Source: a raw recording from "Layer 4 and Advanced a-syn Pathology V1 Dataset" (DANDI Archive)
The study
Alpha-synuclein preformed fibrils (PFFs), which seed Lewy-like aggregates, were injected into mouse primary visual cortex (V1), and neuronal calcium was imaged there in vivo: layer 4 at 3-6 months after injection, and another mouse line at 11-13 months.

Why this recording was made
It is one of many in the collection, not chosen for its content, and may be uneventful. Live Scnn1a-Cre:GCaMP8s mouse 1304, 6 months after injection; fibrils or control is not stated. GCaMP8s, mainly in layer 4 excitatory neurons, brightens when they fire; it does not label aggregates. The run is labelled DG, read as drifting gratings; stimulus times are not stored. Left: two-photon fluorescence. Right: same field, dF/F above each pixel's 30th percentile in this clip, 0% (black) to +68% (white); fine speckle is noise, embossed edges are tissue motion. Raw frames 763-1362 of 1500 at 10 Hz, 4 averaged per frame (0.4 s), 0-59.6 s from clip start; brief events are blurred. Frames were rigidly aligned, smoothed and shrunk from 512 to 320 px; bleaching is not corrected. Spatial scale and depth are not given; the view may be rotated or mirrored.

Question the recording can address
Does fluorescence of individual cells or the whole field change during the run, and if so where, when and how?

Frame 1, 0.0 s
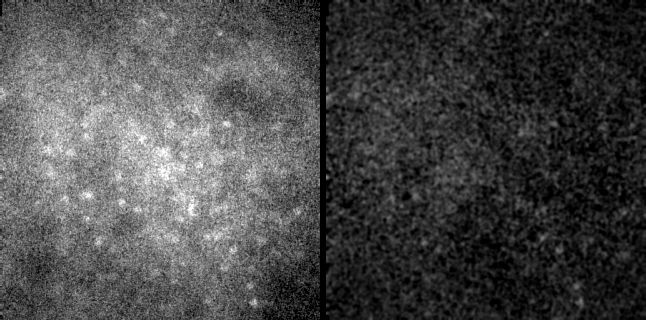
This is the input layer of mouse visual cortex in a living animal: layer 4 excitatory neurons, which receive visual drive from the thalamus, excite one another, are held in check by local inhibitory cells (unlabelled here) and pass activity mainly to layer 2/3. When a GCaMP8s neuron spikes, voltage-gated channels admit calcium and the sensor brightens within tens of milliseconds, so in these 0.4 s averages a cell's flash is a summed trace of recent firing. Drifting gratings normally recruit cells according to orientation, direction and position. The study asks whether seeded alpha-synuclein pathology alters such activity, but this mouse's treatment is unstated and aggregates are invisible here.

At the start, the network is close to its quiet level. Scattered compact bright spots, probably cell bodies, sit in a diffuse glow of dendrites, axons and out-of-focus cells; the dark patch beside them is probably a blood vessel's shadow. Those spots are bright mostly from resting calcium and sensor content, because few stand out in dF/F. Only a couple of small spots near one corner are modestly raised, possibly weakly active cells, while a faint, broad lift around the central neuropil could be low shared activity or slow baseline drift.

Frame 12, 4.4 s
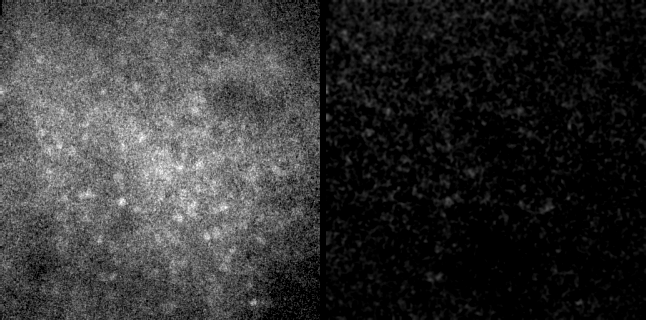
Two neighbouring layer 4 neurons, or possibly two parts of one cell, fire a clear burst while most cell bodies around them stay near baseline. The pair is faint at 0.8 s, peaks at about 2.0 s, then fades through 3.6 s to a trace at 4.4 s. Spiking probably stopped or slowed after about 2.4 s, and the cells' pumps and exchangers then cleared the calcium. Between 1.6 and 2.4 s a few cells near the centre and below the vessel shadow rise more weakly. Shared thalamic input or coupling could explain the near-synchrony, but without stimulus times a grating response cannot be told from spontaneous firing.

The diffuse signal behaves differently: it lifts patchily from 1.6 s, becomes broad by 3.6 s, slightly more on the side of the vessel shadow, then falls about 15% by 4.4 s. Synchronous neuropil activity that ended could do this. An axial shift of the brain is a weaker explanation, because the pattern of resting cell bodies stays much the same as the haze around it dims. The central lift at the start now looks like part of this fluctuation rather than slow drift.

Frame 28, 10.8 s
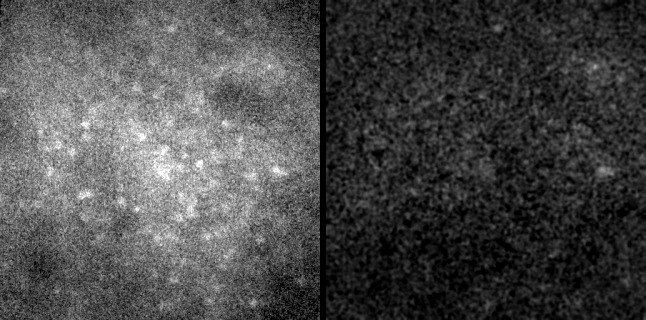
Individual layer 4 neurons fire in turn rather than together, after a quiet stretch at 5.6 and 6.4 s when almost no cell rises above baseline. On the side opposite the vessel shadow, one cell is faintly raised by 6.8 s; a second, above it, brightens by 7.6 s, is strong from 8.4 to 8.8 s, remains visible at 9.6 s and is gone by 10.8 s. This suggests spiking over a second or more, then calcium clearance. A cell near the far lower corner keeps a similar schedule. By 10.8 s, the clearest transient belongs to a different cell beyond the centre, with a weaker patch near the vessel. Such turnover could reflect differing visual preferences or spontaneous firing.

The diffuse signal rises by 8.4 s, loses 12% in 0.4 s at 9.2 s, bottoms out at 10.0 s about 20% below its peak, then returns fully by 10.8 s. In mouse V1, neuropil activity is highly coherent over at least 200 micrometres (PMC5519560), so such a uniform swing could be shared input to dendrites and axons; blood-volume changes or light loss could also scale the whole field. The last traces of the flank and corner cells persist through the trough, which supports genuine activity.

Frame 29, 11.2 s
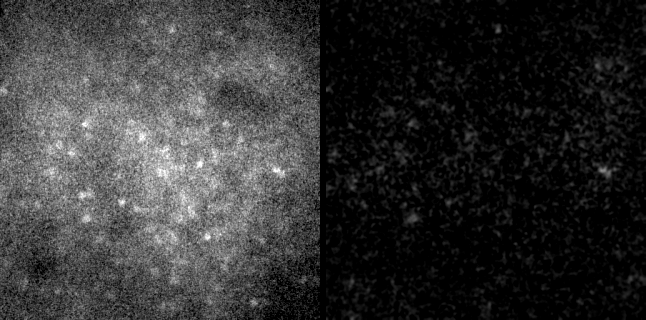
The layer 4 population drops back toward its quiet level, but one cell stays active. The neuron beyond the centre that led at 10.8 s still stands above baseline while the surrounding neuropil signal falls about 9% within 0.4 s, so its calcium rise is probably genuine recent firing. The compact spot near the vessel is gone, leaving a faint haze, and a weak new spot appears on the opposite, lower side.

The fall runs through every part of the field by a similar fraction. Although a few cell bodies in the lower half look crisper, their changes are no larger than the usual frame-to-frame noise, so they do not show that the focus moved. Shared neuropil activity that lapsed, with fast calcium clearance, could explain the loss, as could a change in blood volume or collected light. The vessel-side spot and the new one could be brief spiking or a small focus change; one frame cannot decide.

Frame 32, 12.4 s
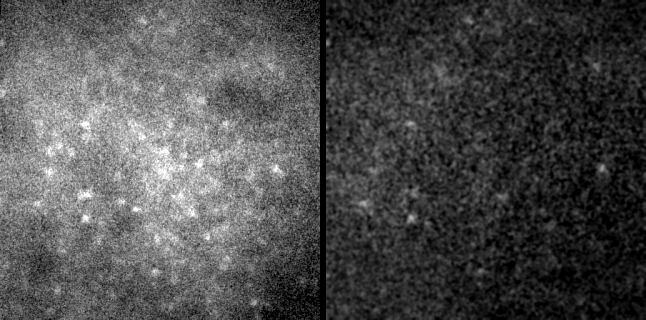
A few layer 4 neurons stay active while the rest of the population remains near rest. The cell beyond the centre, already raised at 10.8 s, stands out through 12.4 s, so it has probably been spiking repeatedly for over a second, although calcium clearance adds a tail. On the opposite, lower side, the weak spot seen at 11.2 s persists and is clearest at 12.4 s. Its survival through this interval's lowest background, at 11.6 s, favours firing. A neighbour becomes clearer from 12.0 s, while another peaks then and fades by 12.4 s, consistent with a shorter burst.

The diffuse signal recovers evenly at 12.0 s, then rises again by 12.4 s almost only on the flank away from the vessel, by roughly 10% against 2 to 3% on the vessel side. That lopsided second step could be regional neuropil activity, or an uneven change in light or focus; a simple change of laser power would brighten both sides alike. A grating response remains possible but untestable.

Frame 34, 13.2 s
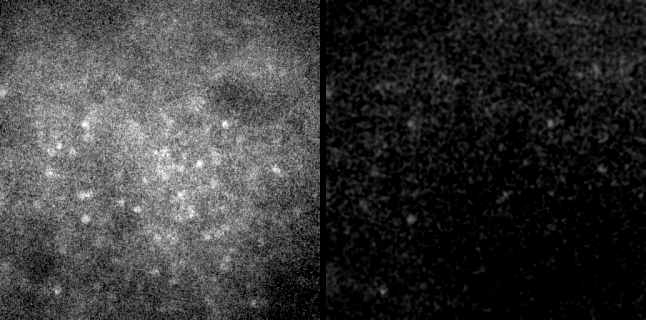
The sparse activity eases: layer 4 neurons that were firing weaken and few replace them. The cell beyond the centre, raised since 10.8 s, has dropped to about half by 12.8 s but stays faintly raised at 13.2 s, so its spiking probably slowed rather than ended. On the opposite, lower side, the strongest cell holds through 12.8 s and weakens later, while its neighbour fades sooner. Meanwhile a cell beside the vessel shadow brightens by 12.8 s and still stands out at 13.2 s, and a weak spot appears toward the lower corner on the side opposite the vessel. Both could be new firing or cells moving into focus.

The diffuse signal barely changes until 12.8 s, then falls about 8% within 0.4 s, in all parts of the field, leaving the lower half lowest. Many cell bodies stay crisp as the haze between them dims, which is what reduced neuropil activity would give; a change in blood volume or collected light could too, and nothing here requires the tissue to have moved.

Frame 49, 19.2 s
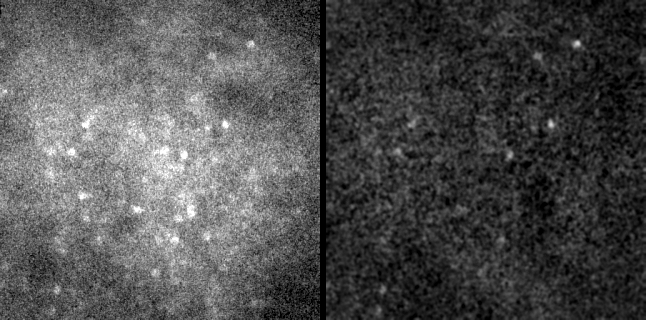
A small, changing set of layer 4 neurons carries the activity while most stay near rest. Two cells on opposite flanks are strong around 14.4 s; the one away from the vessel is weak by 15.2 s and the other, the cell beyond the centre, fades by 16.0 s. A central neuron rises twice, peaking near 16.0 s, sagging by 16.8 s and peaking higher at 18.4 s, as two bouts of spiking would do. Beyond the vessel shadow, another cell is raised by 14.4 s and builds to a strong signal at 18.4 and 19.2 s, when a neighbour joins it; a cell in the lower corner opposite the vessel also climbs from about 17.6 s. These seconds-long signals probably reflect repeated spiking, since GCaMP8s should decay sooner after one burst, though a slow focus shift could add to them.

The vessel-side cell questioned at 13.2 s remains raised through these background swings and strengthens after 17.2 s, making firing more likely.

The diffuse signal lifts at 14.4 s, is low from 14.8 to 18.0 s, then returns broadly. The active cells do not follow this course, so the haze reports something other than their firing: input to the wider neuropil, or a field-wide change in blood volume or light.

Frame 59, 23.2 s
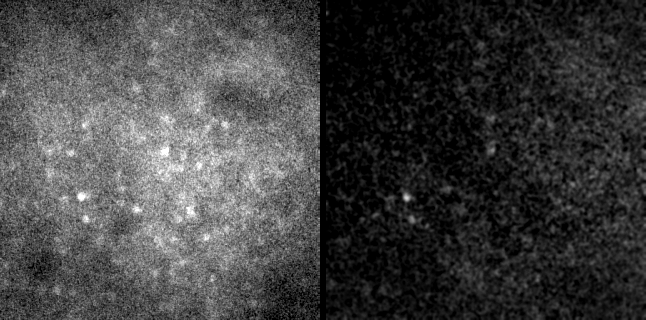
Layer 4 activity passes to new cells while most of the population stays near rest. The neuron beyond the vessel shadow fades from 20.0 s, so its spiking probably slowed and its calcium is being cleared, and the vessel-side cell holds through 21.2 s before weakening. Two cells toward the lower corner opposite the vessel give strong transients, one peaking sharply at 20.8 s, among the largest so far, and the other at 21.2 s, when a cell between them and the centre also flashes; all are fading by 22.4 s. Near-coincident peaks in three cells could reflect shared drive. Two neighbours on that flank then brighten, both strong at 22.8 s and still standing out at 23.2 s against dim neuropil, which favours firing.

The diffuse signal now see-saws: at 20.4 and 20.8 s it is higher away from the vessel, by 22.0 s it has fallen to a similar middling level everywhere, and at 23.2 s it is higher on the vessel side. A change in overall light yield would not produce such opposite gradients; regional neuropil activity could, and so could slight brain tilt or uneven blood-vessel effects.

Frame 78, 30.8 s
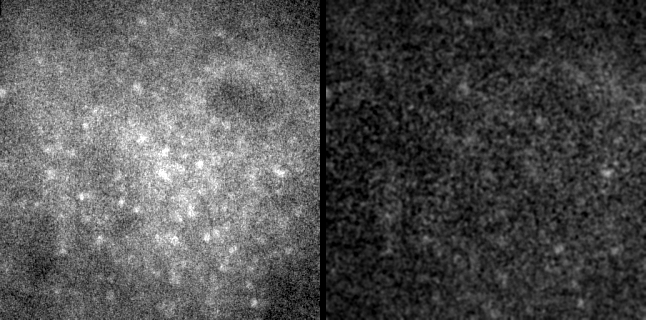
Layer 4 firing thins out after one last sharp transient. Of the two neighbours active at 23.2 s, one is near baseline by 24.4 s; the other peaks at 24.0 s, halves within 0.4 s and keeps a trace at 25.6 s, when nearly every other cell is at or below baseline, and has faded into the background by 27.2 s. That sharp rise and quick fall is the shape expected of a burst followed by calcium clearance. A cell below the vessel shadow, in the place of the one that led at 10.8 s, is weakly raised at 27.2 s, indistinct at 28.4 and 29.6 s, then clearest at 30.8 s with fainter spots in the lower vessel-side corner, so it may have fired twice or moved through focus.

The trough from 25.2 to 26.0 s need not mean the network fell silent: dF/F shows nothing below baseline, so weak firing could be hidden. The diffuse signal returns by 27.2 s, dips around 30.0 s and rises broadly at 30.8 s. Resting cell bodies keep much the same pattern through the trough, so lower neuropil activity, or a field-wide loss of light, explains it better than axial movement.

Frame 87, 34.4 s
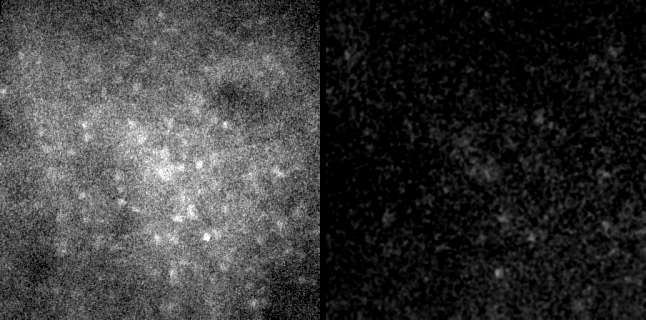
Layer 4 firing stays sparse and weak, with a few cells taking brief turns. The cell below the vessel shadow holds through 31.2 s, then sinks into the background by 32.8 s. It is faintly raised again at 33.6 and 34.4 s, which supports either repeated firing or movement through focus. A cell at the edge away from the vessel stands out at 32.8 and 33.2 s and fades by 33.6 s. One near the upper corner on that side follows, clearest at 33.6 s and only a trace at 34.4 s, as expected for short bursts followed by calcium clearance. A spot just beside the vessel and another in the lower field, raised since 33.6 s, remain visible at 34.4 s despite dimmer neuropil, making firing plausible there.

The diffuse signal leans away from the vessel by 32.8 s, evens out, then falls about 9% by 34.4 s, most in the upper field away from the vessel. This reversal resembles the earlier see-saw. Regional neuropil activity or slight tilt could each produce it, and the cells do not show which.

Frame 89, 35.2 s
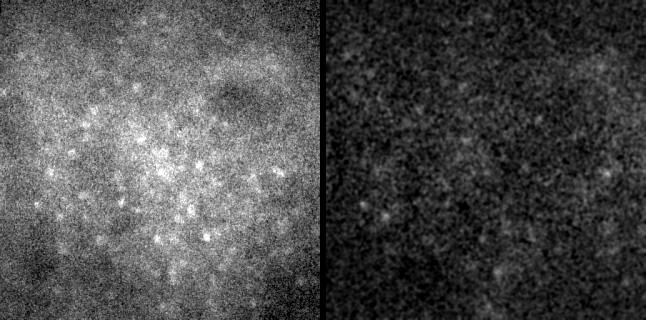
A few layer 4 neurons take over the sparse activity as others fade. On the flank away from the vessel shadow, two neighbours stand out at 35.2 s; one was already faintly raised at 34.4 s, while the other appears only now. The cell below the vessel, probably the one that kept returning earlier, strengthens from a weak patch to a compact signal. Calcium entering during renewed spiking could explain all three. The lower-field cell holds through 34.8 s and then blurs into the background, and the spot beside the vessel weakens sooner, so their firing may have slowed.

The diffuse signal recovers by 34.8 s and rises further, almost everywhere, by 35.2 s, which shared neuropil activity could produce. Some resting cells sharpen as others dim between 34.8 and 35.2 s, slightly more than usual from one frame to the next, so a small focus change is plausible here and could mimic firing in the flank neighbour that newly becomes crisp. Whether the signals outlast the next background drop would help decide.

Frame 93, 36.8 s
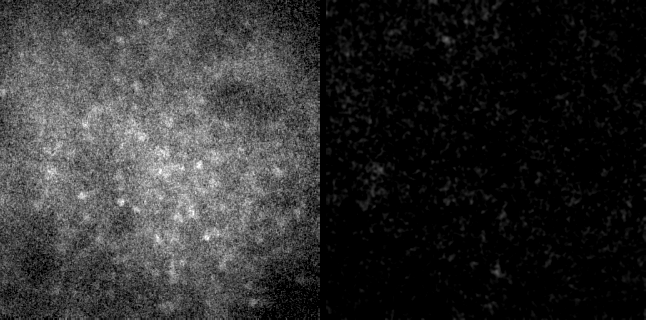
Layer 4 firing subsides, and the trio that led at 35.2 s mostly fails the test of outlasting the background. The two flank neighbours and the cell below the vessel shadow are already weak at 35.6 s, while the surrounding neuropil is still brightening, and are indistinct by 36.0 s. One flank neighbour flickers back faintly at 36.4 s, too weakly to tell renewed spiking from noise or refocusing. In the lower field, a cell stands out at 35.6 s, is joined by a neighbour at 36.0 s, and keeps a trace at 36.8 s against almost black dF/F, which favours genuine firing followed by calcium clearance.

The diffuse signal peaks at 35.6 s and falls stepwise by about 15% over 1.2 s, most on the vessel side. That is slow enough for calcium to clear after shared neuropil activity wanes, and resting cells keep their pattern as the haze drains, so axial movement need not contribute; blood-volume changes remain possible.

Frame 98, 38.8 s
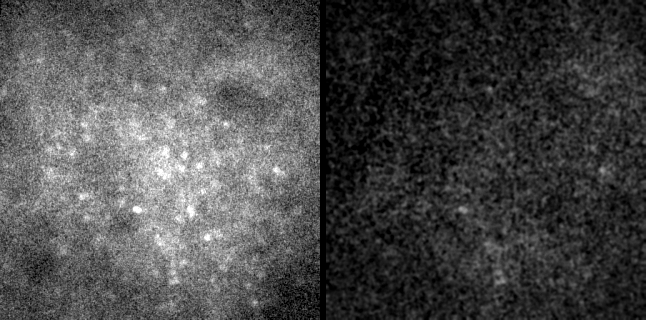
One layer 4 neuron gives the clearest transient in an otherwise quiet network. Lying below the central cluster and away from the vessel shadow, it emerges by 37.6 s, peaks at 38.0 s and still stands out at 38.4 s as the surrounding signal dims. At 38.0 s two cells of the central cluster flicker up more weakly beside it, so local shared drive is possible. A burst begun within 0.8 s would explain the abrupt rise, but the cell remains clearly raised at 38.8 s, so some spiking probably continues. A vessel-side flank cell, in the place of the one that led at 10.8 s, is faint at 38.4 s and stands out at 38.8 s. The lower-field cell, almost lost at 37.2 s, returns as a weak patch, which could be renewed firing or movement through focus.

The diffuse signal bottoms out at 37.2 s, recovers by 38.0 s, dips at 38.4 s and rebounds at 38.8 s, most weakly in the upper corner opposite the vessel. Shared neuropil activity, changing blood volume or light could all do this; the resting cells show no matching change of focus.

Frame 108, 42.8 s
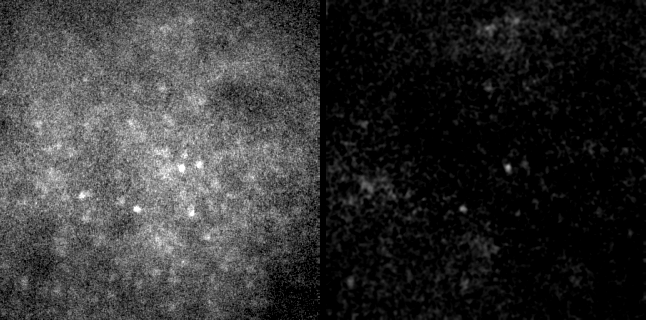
Layer 4 neurons take turns in one of the busier stretches so far, ending with a central cell that gives one of the more convincing transients. While the diffuse signal sits on a high plateau from about 39.6 to 41.6 s, a cell in the far vessel-side corner peaks at 39.2 s, the vessel-side flank cell and a lower-field cell at 39.6 s, a central-cluster cell at 40.0 s and a cell beside the vessel at 40.4 s. Each rises and falls over a second or two, so separate bursts riding on a broadly active network are plausible. A flank cell away from the vessel peaks at 41.6 s and fades by 42.0 s, suggesting a briefer burst. The central neuron then jumps within 0.8 s, is strongest at 42.0 s and remains raised at 42.8 s as the neuropil dims around it; a neighbour equally crisp in raw fluorescence is barely raised in dF/F, so refocusing alone is a weaker explanation.

The cell that led at 38.0 s stays moderately raised throughout and stands out at 42.8 s mainly because its background has dimmed; low repeated firing or a lasting focus shift could explain this.

Diffuse patches on the flank and below the centre by 41.6 s could be local neuropil activity or defocused cells. The later fall spares the flank and a far edge, so it is not a uniform loss of light.

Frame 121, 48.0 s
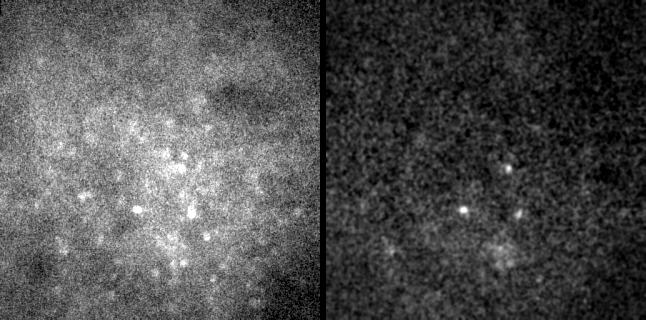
Three layer 4 neurons now carry most of the visible activity, and two show sustained rather than brief elevation. The central neuron stays raised throughout, sagging at 45.6 to 46.0 s and more than doubling at 46.4 and 46.8 s, a step larger than its surroundings make and so probably renewed spiking. The cell that led at 38.0 s appears to sag too, but only because the haze under it dims; relative to its surroundings it climbs fairly steadily to 48.0 s. A third, below the centre, emerges by 44.4 s and strengthens by 48.0 s. One burst followed by clearance cannot account for six seconds, so repeated firing is likelier, though the gradual climbs could also owe something to a slow focus shift. A cell above the vessel shadow stands out at 44.4 s, peaks at 44.8 s and is nearly gone by 46.4 s, consistent with a shorter burst.

The diffuse signal almost vanishes at 45.2 to 46.0 s, returns first in the lower half, then spreads by 48.0 s. Regional neuropil activity could rise in that order; tilt remains possible. Within the patch below the centre, one compact cell is visible by 46.8 s amid haze from neuropil or out-of-focus cells.

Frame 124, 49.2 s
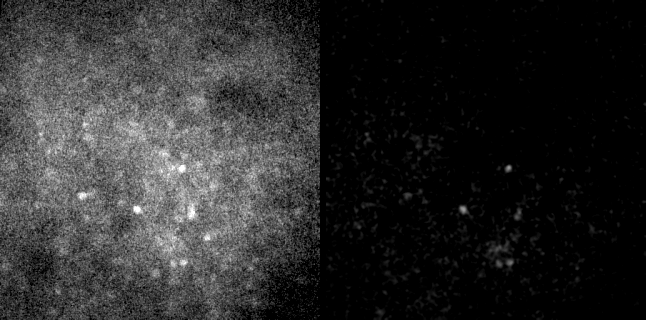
The sustained layer 4 activity eases, and the three leading neurons weaken within about a second of each other while remaining above rest. The third cell, below the centre, weakens through 48.8 s and is faint by 49.2 s. The central neuron rises slightly at 48.4 s before fading, while the cell that led at 38.0 s holds through 48.8 s and weakens at 49.2 s. Slower spiking and calcium clearance could explain part of these falls, but much of each fall comes from losing the overlying diffuse signal; both stronger cells stay well above their surroundings, which supports continued firing.

The patch below the centre partly resolves into two adjacent cell bodies, distinct by 48.8 s. Their persistence favours activity in these cells, although refocusing could sharpen them; neuropil alone now explains the patch less well.

The diffuse signal falls about 14% over 0.8 s, by similar amounts across the field, so the vessel side, which started lower, reaches baseline first. Waning shared neuropil activity or a field-wide loss of light fits such an even fall better than tilt.

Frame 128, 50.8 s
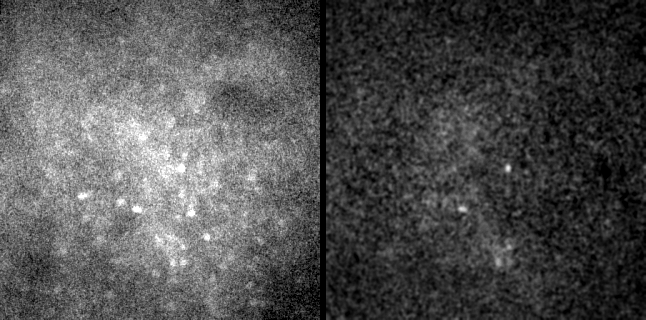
The central layer 4 neuron stays active, so the easing described at 49.2 s goes no further in this cell. It holds about 30% above its surroundings through 50.0 s; its sharp brightening at 50.4 s is mostly the returning haze, with only a modest extra gain that could be renewed spiking. The cell that led at 38.0 s declines instead: its dF/F falls to 50.0 s and then rises with the background, but relative to its surroundings it weakens steadily, so its firing probably slows. A flank cell away from the vessel peaks weakly at 49.6 s and is lost in the haze by 50.4 s. Another, lower on that flank, appears only at 50.4 s, just as it sharpens in raw fluorescence, so its firing is doubtful.

The patch below the centre survives the deepest background loss at 50.0 s as two compact cells with haze around them, so local neuropil activity remains possible beside firing in the cells. The diffuse signal then returns by about a quarter, nearly everywhere, by 50.8 s, as shared neuropil activity or a field-wide change in collected light would do.

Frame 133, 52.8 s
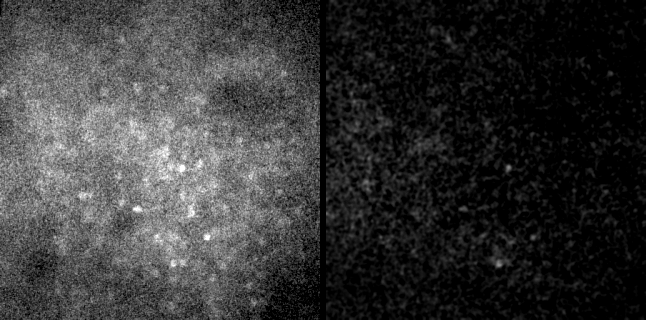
The central layer 4 neuron keeps firing for most of the interval and then eases. It stays near its 50.8 s level through 52.0 s, drops by more than half in dF/F by 52.8 s as the haze drains, yet remains about 20% above its surroundings. One brief burst should clear faster, so continued, slowly tapering spikes are likelier. The cell that led at 38.0 s declines sooner: it is weaker at 51.6 s, merged with the haze at 52.0 s and only modestly raised at 52.8 s. Its survival as the haze thins suggests masking rather than a new burst.

Below the centre, the patch's haze drains with the general background, leaving one compact cell clear at 52.8 s. That favours sustained activity in this cell, and weakens the case I made at 50.8 s for separate local neuropil activity.

The diffuse signal spreads toward the vessel side by 52.0 s, then falls about 13% by 52.8 s, most steeply there. The central cluster brightens and dims with it without any clear change of focus, so shared neuropil activity, blood volume or light fit at least as well as axial movement.

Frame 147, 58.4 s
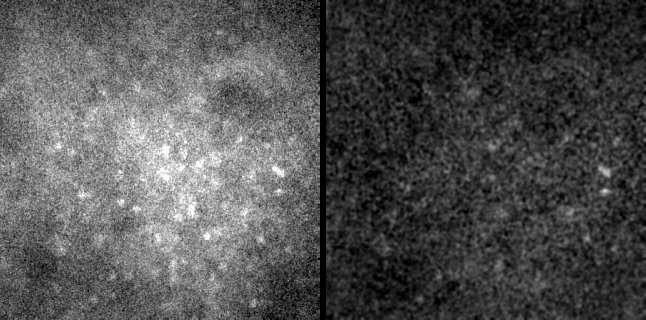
Layer 4 firing shifts from the centre to a pair of cells on the vessel-side flank. The lower of the pair stands out by 53.6 s, stays raised through 56.4 s, keeps a trace at 57.6 s when dF/F is nearly black, and is bright again at 58.4 s. That favours sustained or renewed spiking. Its upper neighbour, in the place of the cell that led at 10.8 s and probably the same one, joins at 54.4 s, sags by 56.4 s, vanishes at 57.6 s, then brightens strongly, so it appears to fire in separate bouts. Shared input could explain the joint rises, though the returning haze adds to them.

The central neuron rallies at 53.6 s, then fades over about 3 s as a neighbour in the cluster takes over by 54.4 s. A flank cell away from the vessel is raised at 55.6 and 56.4 s, consistent with a short burst. The cell below the centre loses its prominence by 54.8 s.

The diffuse signal partly recovers, bottoms out at 57.6 s and rebounds within 0.4 s nearly everywhere; shared neuropil activity, blood volume or light remain unresolved, with little sign that focus changed.

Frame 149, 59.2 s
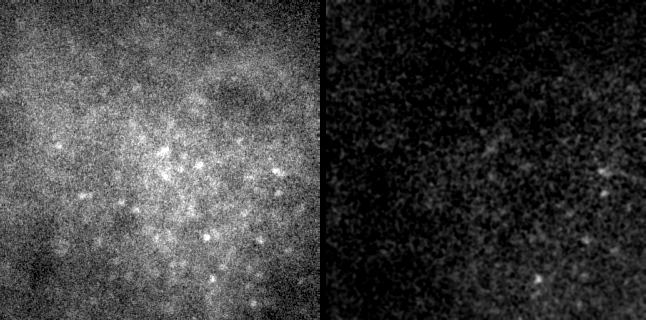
The pair of layer 4 neurons on the vessel-side flank stays active while easing slightly. Both are strong at 58.4 s, a little weaker at 58.8 s while the surrounding signal is still high, and compact but smaller at 59.2 s; relative to their surroundings they hardly change, so any slowing of their firing is slight. They also outlast the background drop, although it is shallower on their side, so this test is weaker here than before.

A cell lower on the same flank climbs from 58.0 s, peaks at 58.8 s and stays raised. In the lower field, another brightens abruptly at 59.2 s, doubling in 0.4 s to become the strongest cell in dF/F while its surroundings dim. A new burst is the likeliest cause, since a rise this fast in one cell against a falling background is what calcium entry gives, though movement into focus could mimic it.

The diffuse signal falls about 8% within 0.4 s, most in the upper field away from the vessel. Reduced regional neuropil activity could produce such a lopsided fall, as could tilt.

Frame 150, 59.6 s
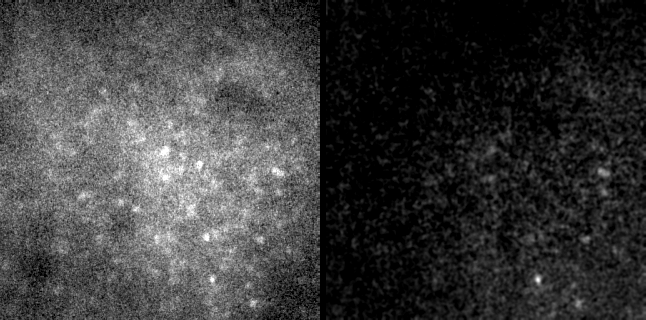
The lower-field layer 4 neuron probably continues a burst as the clip ends. It strengthens and becomes more compact in dF/F at 59.6 s while the neuropil around it barely rises, so calcium entry still appears to outpace clearance. This further rise favours firing, although no decay is recorded and movement into focus could still contribute.

The vessel-side pair fades a little together: both cells lose a modest part of their dF/F and remain visible, the upper one more compact, so both may be slowing, and nothing yet separates their firing. Nearer the lower corner on that side, another cell becomes weakly raised, but it was already crisp in raw fluorescence at 59.2 s, so refocusing alone explains it less well.

The diffuse signal stays low, especially in the upper field away from the vessel, and higher on the vessel side below. Regional neuropil activity could hold such a gradient, and tilt or uneven light remain possible.

